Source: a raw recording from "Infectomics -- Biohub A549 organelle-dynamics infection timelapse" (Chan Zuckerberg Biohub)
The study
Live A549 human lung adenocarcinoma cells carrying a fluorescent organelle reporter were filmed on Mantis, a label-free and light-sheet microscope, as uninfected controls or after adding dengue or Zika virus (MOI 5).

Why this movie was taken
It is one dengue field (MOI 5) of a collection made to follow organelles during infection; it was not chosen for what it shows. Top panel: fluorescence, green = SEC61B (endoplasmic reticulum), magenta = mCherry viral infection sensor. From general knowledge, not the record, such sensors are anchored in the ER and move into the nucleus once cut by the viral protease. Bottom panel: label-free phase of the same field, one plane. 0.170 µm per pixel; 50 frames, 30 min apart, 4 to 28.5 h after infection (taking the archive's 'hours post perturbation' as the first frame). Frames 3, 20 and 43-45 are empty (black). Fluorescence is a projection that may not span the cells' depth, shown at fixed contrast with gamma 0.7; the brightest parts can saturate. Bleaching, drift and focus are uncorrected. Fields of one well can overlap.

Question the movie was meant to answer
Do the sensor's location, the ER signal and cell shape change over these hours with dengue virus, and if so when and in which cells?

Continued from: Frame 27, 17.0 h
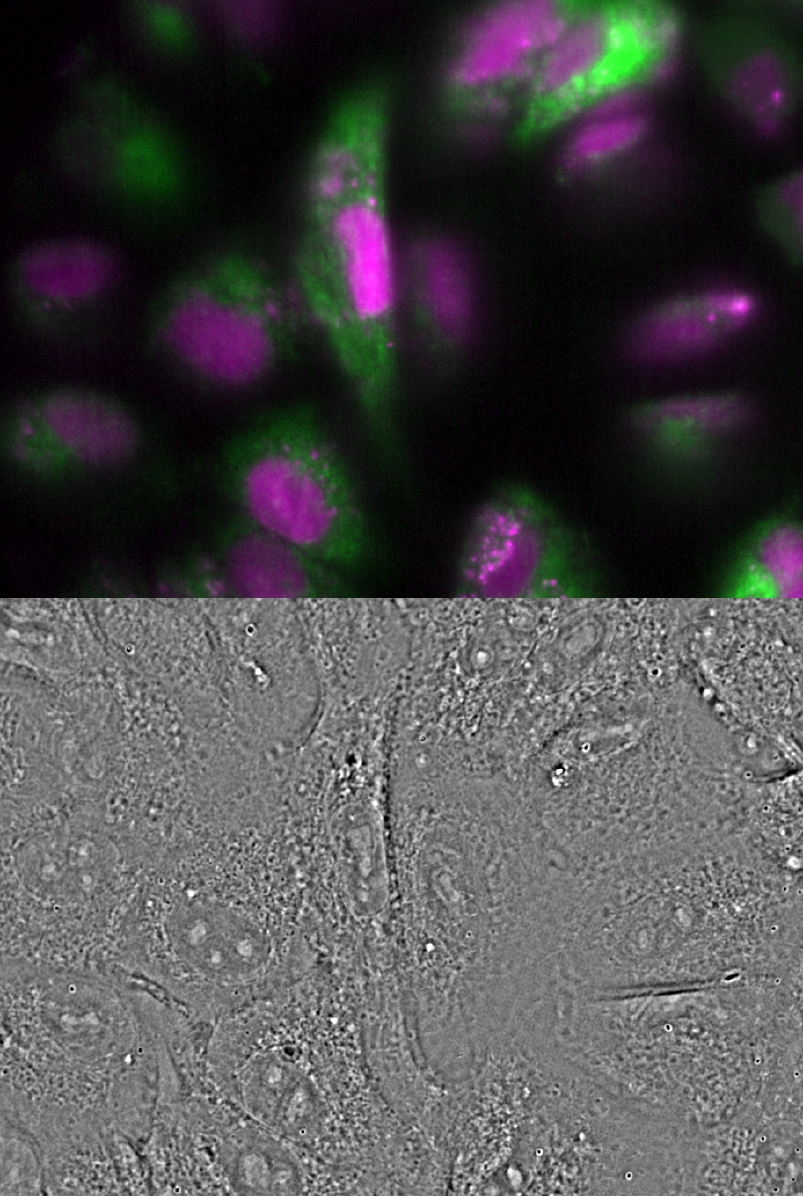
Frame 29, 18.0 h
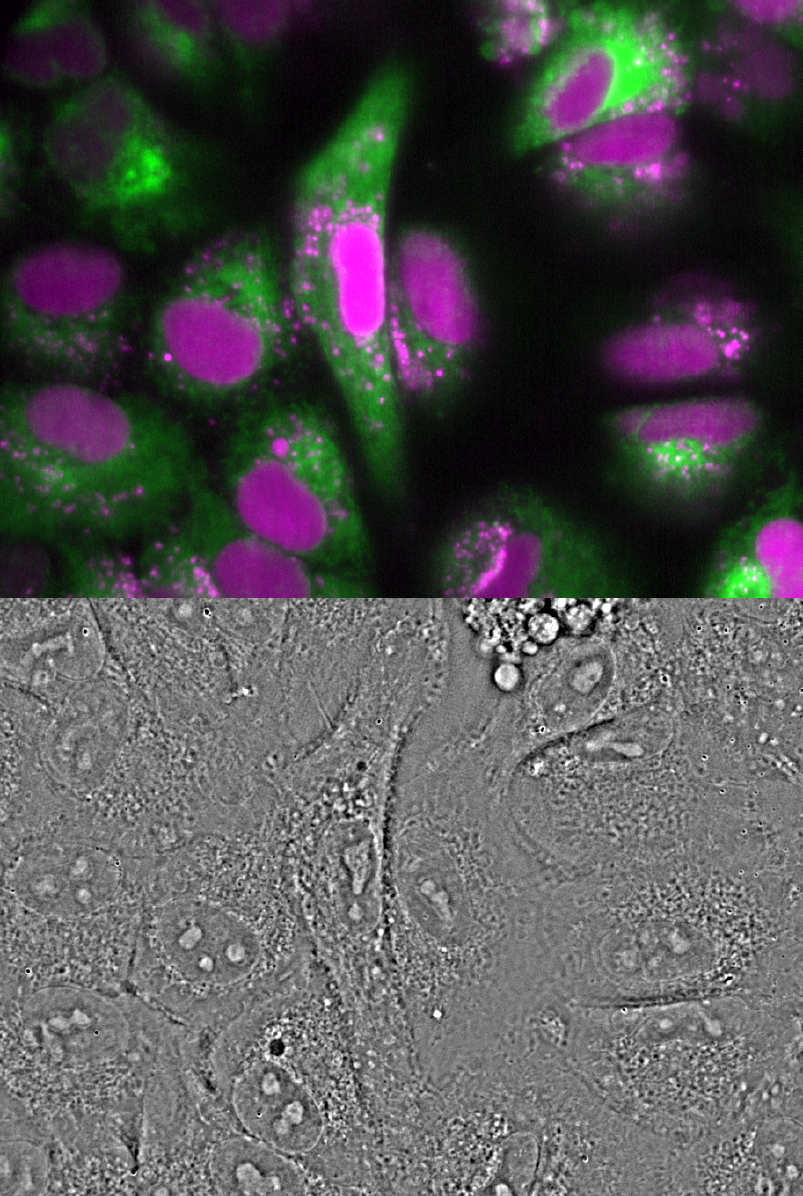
One A549 cell has probably died, the first death seen here. At 17.0 h an mCherry-positive nucleus sits against the SEC61B-bright neighbour; by 17.5 h it has left that place, and by 18.0 h refractile, bleb-like spheres and clumped mCherry lie there, reaching out of view. Blebbing within an hour suggests apoptosis, but the steps from nucleus to fragments were not captured, and debris could have come from a cell outside the field. Uninfected fields filmed the same way show no such collapse at this age, so infection is a reasonable suspect, but one death proves nothing: the newcomer, with far stronger nuclear mCherry, stays attached and intact, as do the cells touching the debris.

The newcomer's ER still fills both tapered ends without obvious clumps, and mCherry puncta now appear in both. Most nuclei look brighter because focus returns; only the late-starting one clearly exceeds its earlier in-focus level, so its sensor fragment is probably still accumulating. SEC61B concentrates beside two other nuclei. One is only faintly mCherry-positive, yet brighter than its own cytoplasm, so its low sensor expression does not exclude a viral ER cluster. An early candidate's large mCherry body matches a dark phase vacuole, again favouring a degradative compartment.

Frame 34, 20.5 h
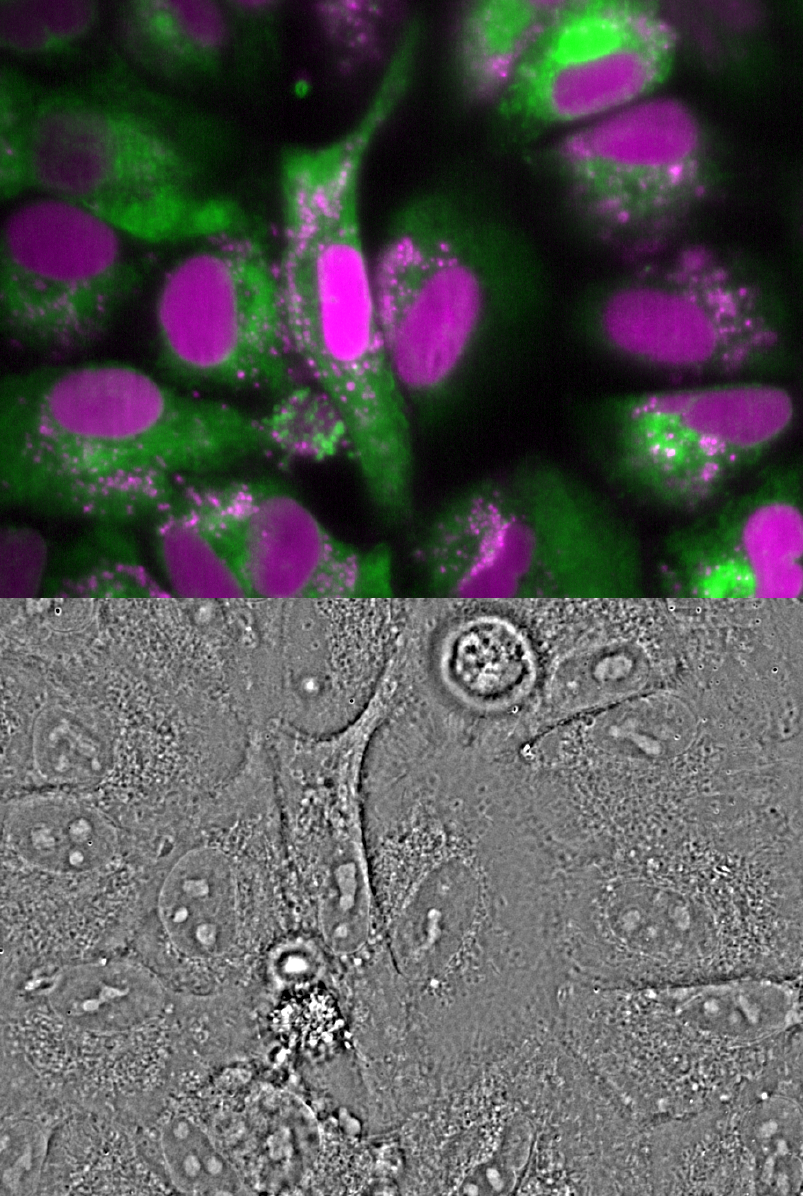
One of the two early infection candidates dies here. At 18.5 h it is still flat, with nucleoli, its mCherry nucleus and its large vacuole. By 19.0 h it is a small, blebbing mass, its SEC61B network broken into vesicles and its nuclear mCherry gone apart from a small round remnant. This abrupt contraction favours apoptosis, and survivors spread SEC61B-filled cytoplasm toward the space. It was among the first cells to show sensor cleavage, so death after a long infection fits, and in other cells dengue begins releasing virus at about 16 h (PMC10104377). Its nuclear signal was only moderate, however, and the near-saturated newcomer survives with continuous ER, although its upper process thins to a tail. Sensor brightness, which also depends on expression, therefore does not set the time of death.

The earlier blebbing body becomes one smooth sphere by 19.0 h, suggesting post-apoptotic swelling. Below the new debris, another cell turns coarse and raised at 20.5 h, possibly contracting too, but mitosis is not excluded.

The low-sensor cell disperses its juxtanuclear SEC61B focus between 19.0 and 19.5 h, so that arrangement is reversible. The SEC61B-bright cell instead compacts its ER beside the nucleus, whose mCherry is as strong as its neighbours', making it worth following.

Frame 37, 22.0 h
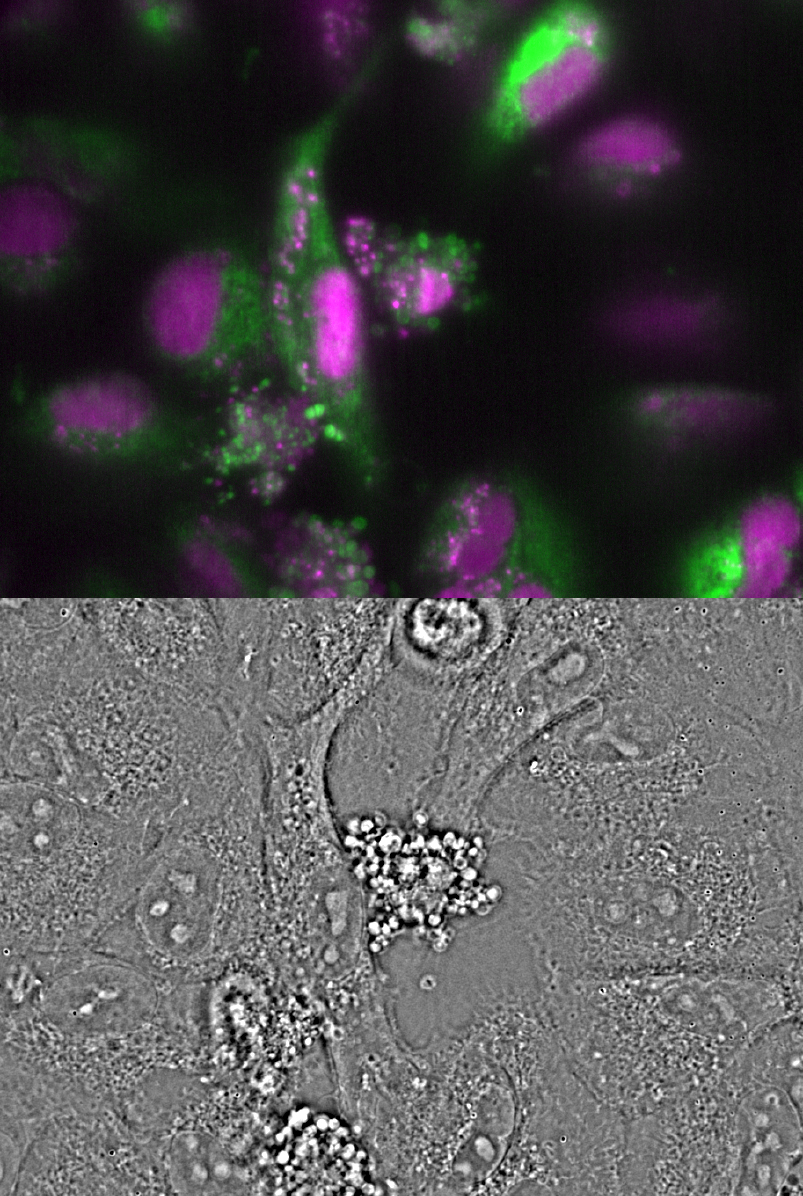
Death is now spreading through the cells around the newcomer. The coarse, raised cell below the earlier debris proves to be dying rather than dividing: by 21.0 h it blebs and its mCherry lies in smooth round bodies, probably nuclear fragments. By 22.0 h these are no longer distinct among SEC61B-labelled vesicles.

The newcomer's other neighbour is still flat at 21.0 h, contracts and blebs by 21.5 h with a shrunken, angular nucleus, and by 22.0 h has a small, dense nuclear remnant. Its ER breaks into peripheral SEC61B spheres while mCherry puncta remain clustered. This rapid sequence suggests apoptosis, with ER fragmentation accompanying collapse rather than preceding it visibly.

This neighbour is the former central cell, and its nuclear mCherry was among the strongest below saturation, so sensor-bright cells are not spared. The newcomer survives, though narrower, with its mCherry vesicles aligned along one process. Dengue killing, local death signals or both could contribute. Imaging stress alone is unlikely, because uninfected cells filmed the same way stay flat. The SEC61B-bright cell keeps its compact ER cap and remains attached; the dimming of distant, intact cells is mainly defocus.

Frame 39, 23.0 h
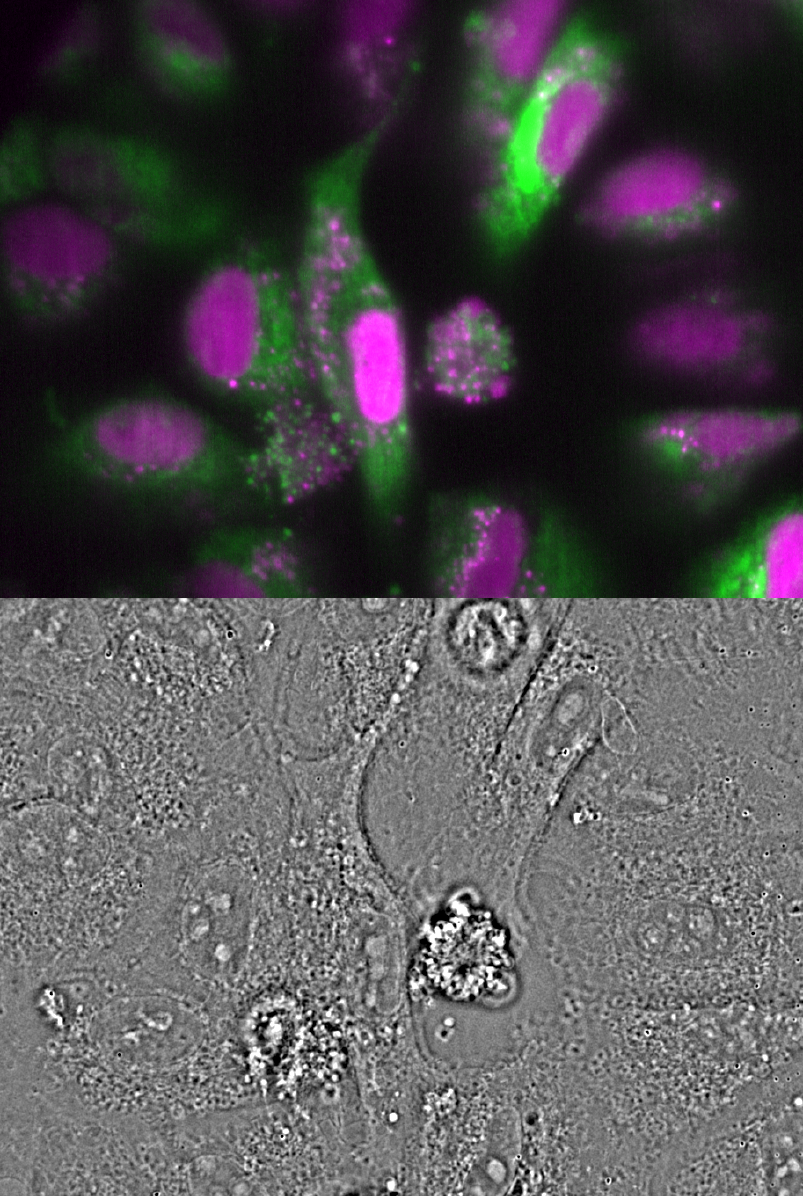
The cell that collapsed beside the newcomer completes its breakdown and nobody else dies. Between 22.0 and 22.5 h its scattered blebs draw into one compact ball, and its small dense nuclear remnant gives way to dispersed mCherry bodies mixed with SEC61B vesicles. By 23.0 h larger smooth mCherry bodies sit at its margin. Nuclear fragmentation in late apoptosis would fit, though release of soluble mCherry from a leaking nucleus is also possible.

The newcomer stays attached beside this corpse with a saturated nucleus, continuous ER in both processes and dispersed mCherry vesicles, so strong sensor signal still coexists with survival.

The SEC61B-bright cell advances several micrometres relative to its neighbours, toward the space left by the dead. Its compact ER cap becomes a strip along the nucleus with dimmer ER stretching ahead. Migration could rearrange the ER this way, but viral ER clusters also move and merge in other flavivirus work (PMC10754076), so the change of shape does not tell them apart.

Most nuclei brighten as focus returns. One at the lower right edge approaches saturation. It is not a new candidate: it belongs to what is probably the cell that rounded up at 9 h, and it has been among the brightest nuclei since about 11.5 h, with a dense SEC61B mass beside it.

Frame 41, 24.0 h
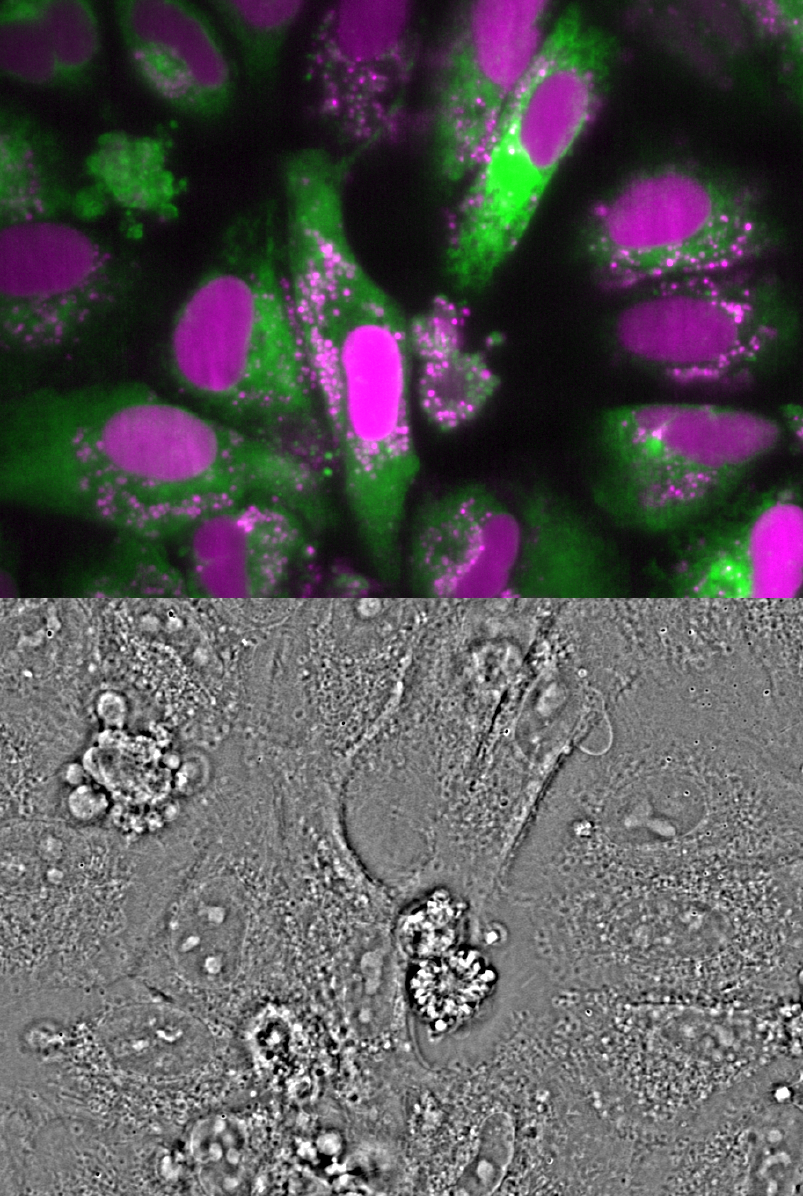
Apoptosis-like death now reaches the cell with the weakest sensor signal. This SEC61B-positive cell is still flat at 23.5 h, but by 24.0 h it is a contracted mass ringed by large blebs, its ER packed into SEC61B-filled lobes with little mCherry. Such a collapse within half an hour matches the earlier deaths. Its nucleus was dim but had exceeded its own cytoplasm since about 9 h and its ER had once gathered beside the nucleus, so it was probably an infected cell with little sensor rather than an uninfected bystander. Neighbour-derived death signals remain possible.

Beside the newcomer, the corpse constricts into two lobes; a smooth mCherry body in one lobe at 23.5 h has given way to puncta. Whether it is splitting into apoptotic bodies or only changing shape is not clear. The newcomer survives with a saturated nucleus and continuous ER.

In the SEC61B-bright cell, dense ER shifts from the nuclear flank to its gap-facing pole, so the mass is mobile. The lower-right cell stays near saturation beside dense SEC61B patches. Refractile bodies appear at the lower edge, but the mCherry nucleus there remains intact. The field-wide sharpening of nuclei and puncta is refocusing.

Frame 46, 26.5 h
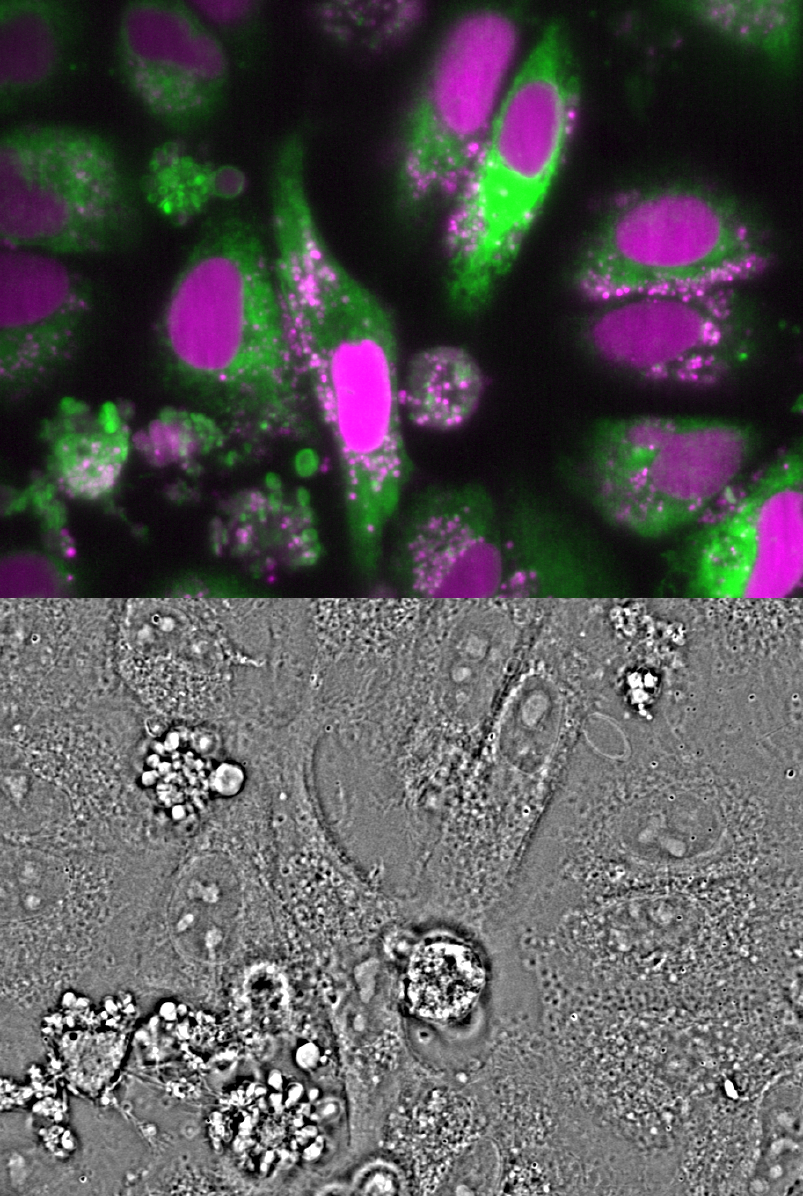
Apoptosis-like death continues through the cells left of the newcomer. The lower-edge cell whose nucleus was still intact at 24.0 h is a blebbing mass around a small nuclear remnant by 24.5 h, so the refractile bodies there were probably its early blebs. Its flat neighbour dies during the unsampled interval before 26.5 h: mixed mCherry and SEC61B fragments replace its nucleus and reticular ER. This was the late starter, whose sensor began to move only at 12.5 to 13 h and whose nucleus had become one of the brighter ones by 24.5 h, so it collapsed within about 14 h of its first visible cleavage. A dim cell at the upper right also blebs by 24.5 h and then shrinks to refractile remnants, so death is not confined to one cluster.

The corpse beside the newcomer becomes one smooth, puncta-filled sphere, probably by post-apoptotic swelling. The newcomer itself survives, slimmer, with a saturated nucleus and continuous ER.

The SEC61B-bright cell keeps its ER mass toward the gap, whereas the lower-right cell's neighbour loses its compact SEC61B focus. The lower-right cell, now more in view, pairs dense ER with near-saturated nuclear mCherry. High expression of both reporters or an infection-related ER cluster could each explain that.

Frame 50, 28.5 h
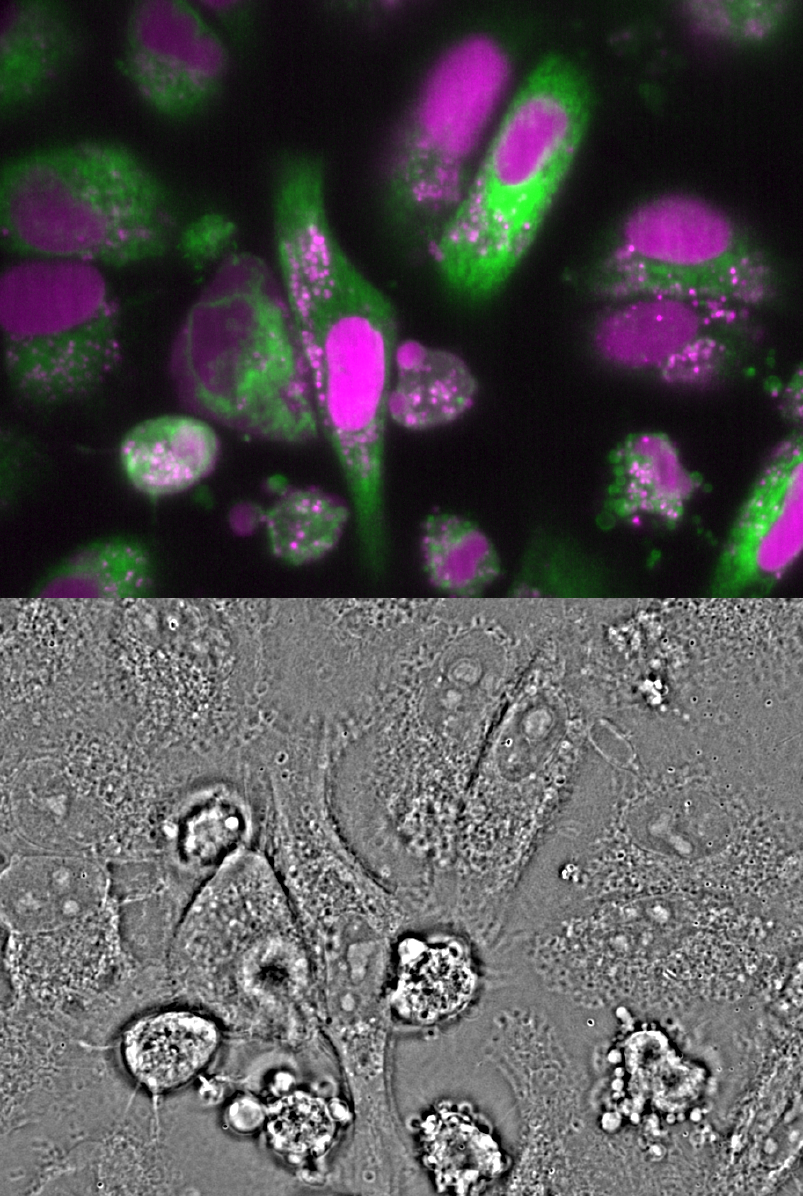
Apoptosis-like collapse claims two more mCherry-positive cells: one below the newcomer blebs progressively from 27.0 h, and one beside the lower-right candidate, which earlier carried a juxtanuclear SEC61B focus, goes from flat at 27.5 h to contracted and blebbing at 28.0 h. Both keep dense, shrunken nuclear remnants at 28.5 h.

The newcomer's left neighbour, which is the surviving one of the two early candidates, changes more informatively. Between 28.0 and 28.5 h its nuclear mCherry falls and spreads to the cell margin, its edges pull in, and a SEC61B rim still outlines the nucleus. Its nuclear barrier has probably become leaky. Early apoptosis fits, but mitotic entry is not excluded.

Adjoining remains at the lower left draw together into one smooth oval, while the corpse beside the newcomer grows an mCherry-filled bleb, suggesting soluble sensor continues to redistribute after collapse.

The newcomer and lower-right candidate survive with very bright nuclei and no ER collapse. Uninfected wells keep dark nuclei and lose almost no cells over these hours, so both the nuclear sensor and the deaths are associated with dengue exposure, but how bright a nucleus is has not predicted which infected cell dies by 28.5 h.

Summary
Dengue polyprotein is made and cleaved at the ER, so the viral protease should free the mCherry sensor to enter the nucleus while SEC61B reports the membrane the virus remodels. At 4 h these A549 cells are flat, with mCherry in a faint ER-like pool and in bright perinuclear, probably degradative, bodies, and little in nuclei. From about 4.5 h nuclei gain mCherry one cell after another while the ER-like pool fades. A cell migrating into the gap gains the most, nearing saturation by 11 h, yet it keeps crawling, reverses polarity after 13 h and stays intact to the end. Two margin cells probably divide, at about 9 and 16.5 h. From about 17.5 h cells begin to contract and bleb, most within a frame or two. Deaths recur at about 19, 21, 21.5, 24, 24.5, 27 and 28 h, with one more in the unsampled interval before 26.5 h. The ER breaks into SEC61B vesicles as each cell collapses, and shrunken nuclear remnants persist in some. Survivors migrate, spread and rearrange their ER.

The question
The sensor's location clearly changes, and uninfected wells show that this goes with dengue. In three uninfected fields nuclei stay darker than their cytoplasm almost throughout, and mCherry keeps its level in the ER network; here that level, relative to SEC61B, falls by about 70% between 4 and 18.5 h as nuclei fill. Sensor cleavage fits this better than leakage, rising expression or bleaching. Onset differs: two cells beside the gap from 4.5 to 6.5 h, the central cell mainly from 9 to 15 h, a cell next to the early pair only from about 13 h, and a low-sensor cell whose dim nucleus exceeds its cytoplasm from about 9 h. A lower-right cell is bright from about 11.5 h. SEC61B gathers beside some nuclei, and overt fragmentation comes with collapse. Shape changes sharply in dying cells from 17.5 h; two other dengue fields of this well, which may overlap, also accumulate corpses, while three uninfected fields showed one clear death. Defocus (7, 16.5, 17, 22 and 22.5 h) limits intensity comparisons, and these are few wells without a second infection marker.

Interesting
First, nuclear brightness does not predict who dies. The two brightest cells here survive, but the weakest dies, and so do the central cell and the late starter with fairly bright nuclei. In the other two dengue fields, cells with near-saturated nuclei collapse at about 21 and 23 h, so brightness gives no general protection. It probably mixes expression with cleavage; the nuclear-to-ER ratio of each cell is the better infection clock. I am confident of this. A live caspase reporter with dsRNA staining would test whether death follows viral load or signals from neighbours.

Second, the migrant's left neighbour, an early candidate, loses nuclear mCherry to its cytoplasm at 28.5 h while a SEC61B rim remains. The nuclear permeability barrier may fail before the envelope breaks down. Confidence is moderate, from one cell. Minute-scale imaging with a nucleoporin marker, DNA dye and caspase inhibitor would separate this from mitosis.

Third, juxtanuclear SEC61B masses form, move and disperse. They occur in cells whose sensor has moved, including the low-sensor cell, and compact ER foci are more frequent in the dengue fields than in uninfected ones, though not exclusive to them. Other work describes flaviviruses gathering ER into perinuclear main replication compartments, which rise from about 16 h in Zika infection and also form with dengue (PMC10754076). These masses may be such compartments, but repolarisation is not excluded; dsRNA and NS4B labelling with a centrosome marker would decide.

